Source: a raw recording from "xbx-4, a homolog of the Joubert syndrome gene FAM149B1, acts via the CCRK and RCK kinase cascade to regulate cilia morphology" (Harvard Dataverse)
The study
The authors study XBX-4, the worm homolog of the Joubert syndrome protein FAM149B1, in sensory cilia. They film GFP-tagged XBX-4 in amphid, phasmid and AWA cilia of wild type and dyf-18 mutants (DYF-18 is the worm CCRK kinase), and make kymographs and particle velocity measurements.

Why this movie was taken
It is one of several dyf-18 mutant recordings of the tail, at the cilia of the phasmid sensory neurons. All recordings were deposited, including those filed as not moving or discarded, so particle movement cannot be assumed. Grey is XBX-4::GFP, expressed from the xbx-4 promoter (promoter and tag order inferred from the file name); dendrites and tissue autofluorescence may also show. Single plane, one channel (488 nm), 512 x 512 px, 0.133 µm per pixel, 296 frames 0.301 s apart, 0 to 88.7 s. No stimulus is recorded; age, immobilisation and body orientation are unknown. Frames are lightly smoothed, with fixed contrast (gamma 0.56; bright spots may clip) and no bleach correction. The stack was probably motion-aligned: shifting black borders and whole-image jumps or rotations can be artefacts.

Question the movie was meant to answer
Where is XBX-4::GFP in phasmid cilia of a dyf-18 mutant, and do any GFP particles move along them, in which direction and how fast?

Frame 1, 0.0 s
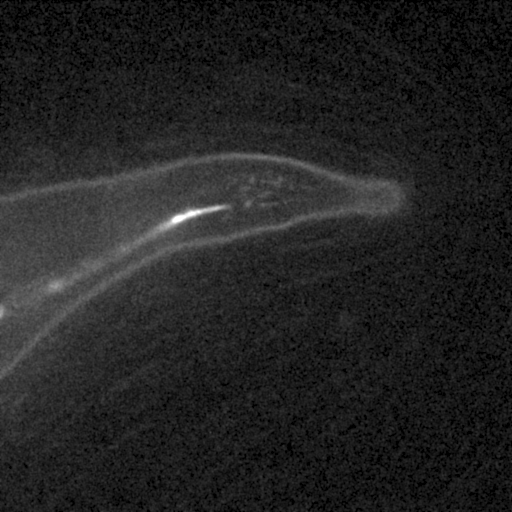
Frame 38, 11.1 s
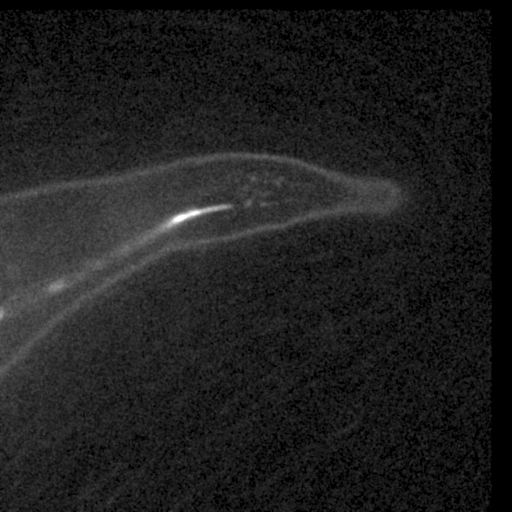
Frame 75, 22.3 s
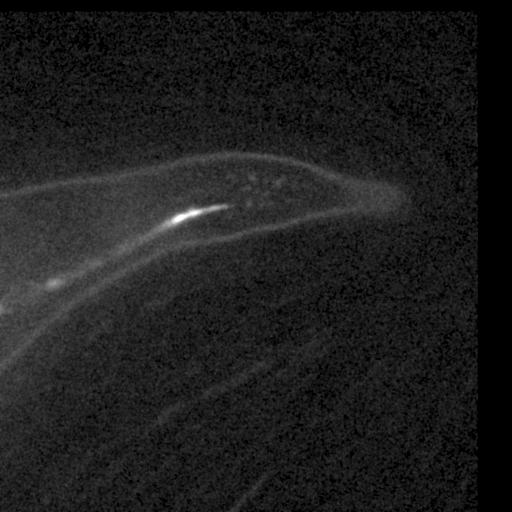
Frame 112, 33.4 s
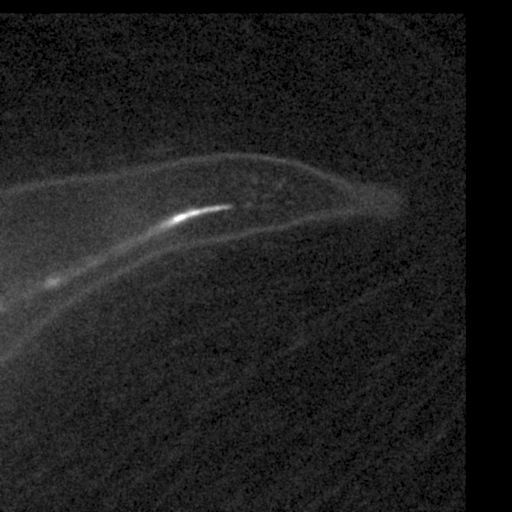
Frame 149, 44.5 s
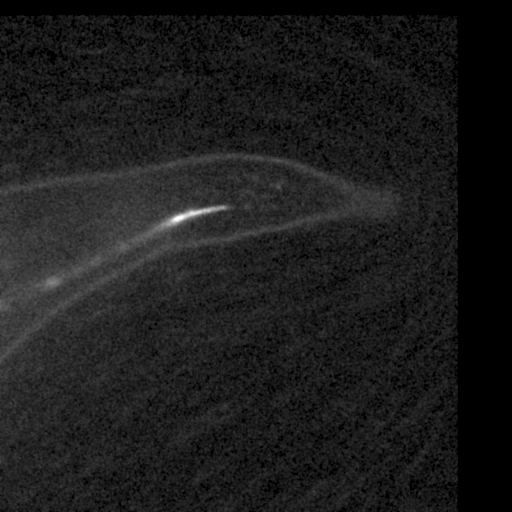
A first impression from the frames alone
XBX-4 moves toward the ciliary tip without DYF-18, but more slowly than either kinesin-2 usually runs. The notes follow faint XBX-4 packets outward at about 0.2 to 0.4 µm/s (0 to 5, 17 to 28, 30 to 37 and 59 to 66 s) while the basal patches stay fixed. In other work, kinesin-II alone moves at about 0.5 µm/s and OSM-3 alone in distal segments is faster, so simply swapping one motor for the other would not explain this speed. Inference: the trains may pause or drag against each other, the motors may be poorly activated because DYF-5 is not switched on, or XBX-4 may bind trains only intermittently and so advance more slowly than the trains do. The last option would mean slow cargo on normal trains. This is one animal, and the packets are faint against a bright standing pool.

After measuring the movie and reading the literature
Slow outward XBX-4 packets in a dyf-18 cilium
In this worm lacking the kinase DYF-18, two packets of the cilium protein XBX-4 could be tracked moving slowly toward the cilium tip, at about a third to a half of a micrometre per second; one of three other mutant recordings looks alike, but whether the missing kinase causes the slowness is untested.

What cannot be said comes first. The movie carries one colour, so it cannot show whether XBX-4 lags its train or the train is slow. Slow outward movement appears in 2 of 4 dyf-18 recordings, and clear fast movement in 1 of 2 wild types. That is too few to assign the slowness to the mutation, and scoring was not blinded.

What is seen is nevertheless solid for this one cilium. A kymograph along the ridge gives one outward velocity peak at 0.30 µm/s, z about 9, with almost nothing inward. It survives without my registration and with other filters. Two single tracks pass a shuffled threshold, at 0.30 and 0.45 µm/s, in two of the reader's four windows. Basal patches stay fixed. The bootstrap range is 0.30 to 0.50, and the first third of the movie peaks at 0.60. So most, not all, movement is slower than kinesin-II alone, about 0.5 µm/s. The 0.45 track does not exclude kinesin-II.

Elsewhere, dyf-18 movie 155 gives tracks at 0.25 and 0.30 µm/s, but its z of 4-6 is no larger than noise found beside cilia at other speeds, and fast faint packets would be missed there. Movies 171 and 173 have no passing track, though slow packets of 5% brightness would have shown. Wild-type 220 peaks at 0.85 µm/s, 0.65 proximally and 1.05 distally, close to the published 0.7 and 1.1. Wild-type 203 is ambiguous, and both wild types carry a weak secondary slow signal.

The likeliest reading is transport with weakened motor drive. DYF-18 is needed for full DYF-5 activity, and loss of DYF-5 is said to reduce kinesin-2 speed in the title of a paper I could not open. Against it, an opened paper states that worm CCRK-homolog mutants show only small changes in IFT rate. Poor condition of these animals, or intermittent attachment as shown for kinesin-II in wild-type phasmids, would then be needed. All of this is inference.

The data are single plane, with no projection; smoothing and line averaging cannot by themselves create one-way motion, as the inward and shuffled controls show. Overlap of two cilia on one line was not tested.

The deposit says velocities in wild-type and dyf-18 phasmids were quantified, so the authors hold this measurement; their paper could not be opened. I score it as a real but modest new case of a known kind. Filming XBX-4 with an IFT-B marker in dyf-18 would decide it.

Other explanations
1. Animal condition (anaesthetic, temperature, light damage, health), about 27%. For: half the dyf-18 movies show no tracks; immobilisation and age unrecorded; IFT rates said to change little in CCRK mutants. Against: two separate dyf-18 recordings agree. Not testable here.

2. XBX-4 attaches intermittently and lags normal trains, about 13%. For: switching on and off trains lowers apparent kinesin-II speed in phasmid cilia. Against: in wild-type 220 XBX-4 moves at normal IFT speed, so lag would have to arise only in the mutant. Untested.

3. Kinesin-II alone at 0.5 µm/s, about 8%. The 0.45 track and the upper bootstrap limit (0.50) allow it; the 0.25-0.30 tracks do not fit. Kinesin-II is reported in distal segments of such mutants. The reader's claim that a motor swap cannot explain the speed is thus only partly supported.

4. Artefact or overlap, about 7%. Drift, alignment, inward and off-axis controls argue against. Foreshortening from 0.85 to 0.30 needs about 70 degrees of tilt, unlikely for a roughly 6 µm in-focus cilium. Two cilia overlapping on one line could blend packets; not tested. In 155 a blurred, shifted frame 144 (43 s) contaminates the end of its second track, not its first.

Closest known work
Nearest opened: PMC8500422, which states that worm CCRK-homolog mutants show only small changes in IFT rates and that kinesin-II enters distal segments. Same gene class and organism; it concerns IFT generally, not XBX-4. What may be left as new is the slow speed of XBX-4 itself in two dyf-18 phasmid cilia, unless the source paper's own velocity table already gives it.
- Maurya and Sengupta 2021 (PMC8692433, not openable): same protein, mutant and movies; values unread.
- Burghoorn 2007 (PMC1855366, tried, not open; title): dyf-5 mutation reduces kinesin-2 speed.
- Yi 2018 Traffic (not open; title): MAK and CCRK regulate kinesin-2 motility in worm cilia.
- PMC11043347 (passages read): kinesin-II switching lowers apparent speed in wild-type phasmids.
- PMC4686109 (passages read): reference speeds 0.5, 0.7, 1.1 µm/s.
- PMC12158429 (passages read): poorly activated OSM-3 moves slowly; motor mutation, not dyf-18.
- PMC9391949 (opened): DYF-18 needed for full DYF-5 activity; no transport data.
- PMC13126320 (passages read): XBX-4 behaviour, no transport in them.

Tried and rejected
- Drift or alignment as the source: rejected.
- Slow bias of the method: rejected at 10-20% packet brightness in the main movie. Not rejected for faint fast packets: 5% packets are missed in the main movie, and in 155 even 10% at 0.9 µm/s is missed.
- Peaks at 0.85-1.5 µm/s in 171 and 173, similar or stronger inward (inward z 3.8 and 5.3): treated as frame-synchronous noise.
- Excerpting: frames with jumps (220 after 24 s, 203 before 20 s, 155 after 57 s, 171 before 43 s, 173 before 3 s) were excluded after seeing kymographs, unblinded. The main movie was used whole.
- Processing: single plane, so no projection. Gamma was inverted; smoothing, a 5-px line average and a high-pass were applied; none creates direction, as shuffled and inward controls show. Clipping affects only a few pixels (57 in the first frame).
- Inward tracks in 220 and 203 (one each) not pursued.
- Papers not openable or found: checks.

